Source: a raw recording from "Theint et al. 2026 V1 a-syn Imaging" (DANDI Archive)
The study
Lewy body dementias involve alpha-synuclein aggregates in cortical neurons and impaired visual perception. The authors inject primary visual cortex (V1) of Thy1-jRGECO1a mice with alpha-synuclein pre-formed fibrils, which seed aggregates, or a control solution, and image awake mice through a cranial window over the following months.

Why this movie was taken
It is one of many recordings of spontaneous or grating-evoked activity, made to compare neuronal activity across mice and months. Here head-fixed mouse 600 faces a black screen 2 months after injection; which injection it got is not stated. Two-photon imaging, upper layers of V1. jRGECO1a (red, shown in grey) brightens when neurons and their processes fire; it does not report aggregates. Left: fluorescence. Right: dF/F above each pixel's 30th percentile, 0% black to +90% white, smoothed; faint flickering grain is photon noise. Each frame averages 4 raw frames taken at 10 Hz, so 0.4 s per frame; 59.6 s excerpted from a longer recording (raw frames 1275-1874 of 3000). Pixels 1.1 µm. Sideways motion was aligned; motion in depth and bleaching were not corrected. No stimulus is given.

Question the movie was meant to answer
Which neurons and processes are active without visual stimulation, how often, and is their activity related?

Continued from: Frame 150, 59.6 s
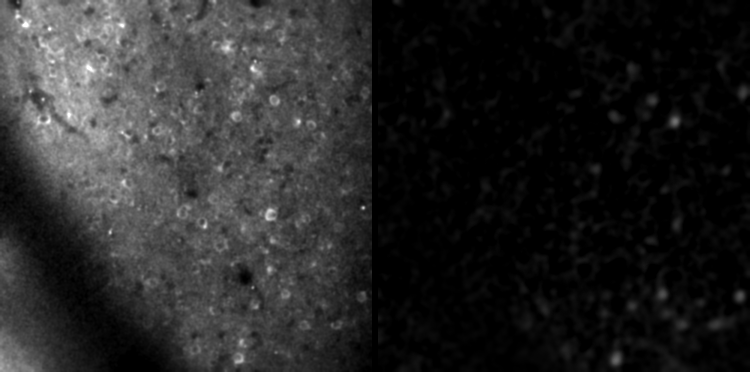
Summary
Excitatory neurons in upper V1, mostly pyramidal cells, keep firing in front of a black screen. Spikes admit calcium and jRGECO1a brightens; in these mice it halves in about 110-180 ms (PMC6181368), so 0.4 s frames follow stops in firing closely. Recurrent circuits, thalamic input and arousal probably supply the drive. Activity begins sparse at 0.0 s. The neuropil, which pools calcium from many axons and dendrites, then lifts the field 4-10% above its median about nine times, near 1.2, 9.6-12.0, 14.4-15.2, 18.0, 24.4, 26.4, 36.8-38.8, 44.4-47.6 and 49.6 s, with weaker rises between, as at 42.8 and 57.6 s. They come irregularly and last from one frame to about three seconds. Each recruits a different, staggered set of somata. Sudden field-wide drops (13.2, 19.6, 36.0, 39.2 s) leave the tissue in register; they may be real pauses, though the vessel shadow usually dims as much, so a brightness change may contribute. Activity ends sparse at 59.6 s.

Resting structures change most at 44.4-47.2 s and more briefly near 9.6 s, so depth shifts probably inflate those rises; smaller mismatches occur at 18.0 and 26.4 s.

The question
The movie answers it partly. Scattered somata across the field are active without stimulation, and a few have visible processes (0.0, 18.0 s). Among 209 sites that lit up at least once, a typical one did so about three times in the minute and the busiest 14; on average 4% were active in a frame and at most 11%, at 12.0 s. These counts depend on threshold, and 0.4 s averages hide single spikes. Activity is related: the number of active sites follows the neuropil (r = 0.76), and sites correlate weakly (mean r = 0.19, against 0 when their timing is shuffled). With the field-wide signal removed, only a small excess remains between sites within about 25 µm (r = 0.09). Brightness and depth changes can add to the common part. With the injection unstated, this says nothing about alpha-synuclein's effect.

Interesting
1. Only some neighbours fire together beyond chance: the trio at 9.2-9.6 s (r about 0.4 after removing the field-wide signal) and the ensemble at 44.8-47.6 s, whose correlation comes mainly from that one episode. The adjoining bodies (32.0, 48.8-50.0 s), of which the upper is the edge neuron of 18.0 and 26.4 s, and the ring-shaped and compact cells beside the largest dark round spot (50.8-56.8 s) look linked when they overlap, but are not correlated over the minute once the field-wide signal is removed. Shared input or mutual excitation could bind the first two groups. Moderately sure of the difference, unsure of the cause. Test with longer, motion-corrected recordings, then single-cell photostimulation.

2. Some neuropil rises coincide with depth shifts (9.6, 44.4-47.2 s), others show little (14.4, 24.4 s). Arousal depolarises V1 and then hyperpolarises it (PMC5883328), but in darkness excitatory V1 cells hardly respond to locomotion (PMC5030095), so movement need not be the driver. Fairly sure of the pairing, unsure that it is neural. Test with pupil and running records, volumetric imaging and a calcium-insensitive reference fluorophore.

3. Some cells fire strongly while the neuropil is quiet, such as the ring-shaped cell at 12.8 s and, with its compact neighbour, at 54.0 s. Neurons may differ in how closely they follow the population. Moderately sure. Test by measuring population coupling over longer recordings, repeated across days.

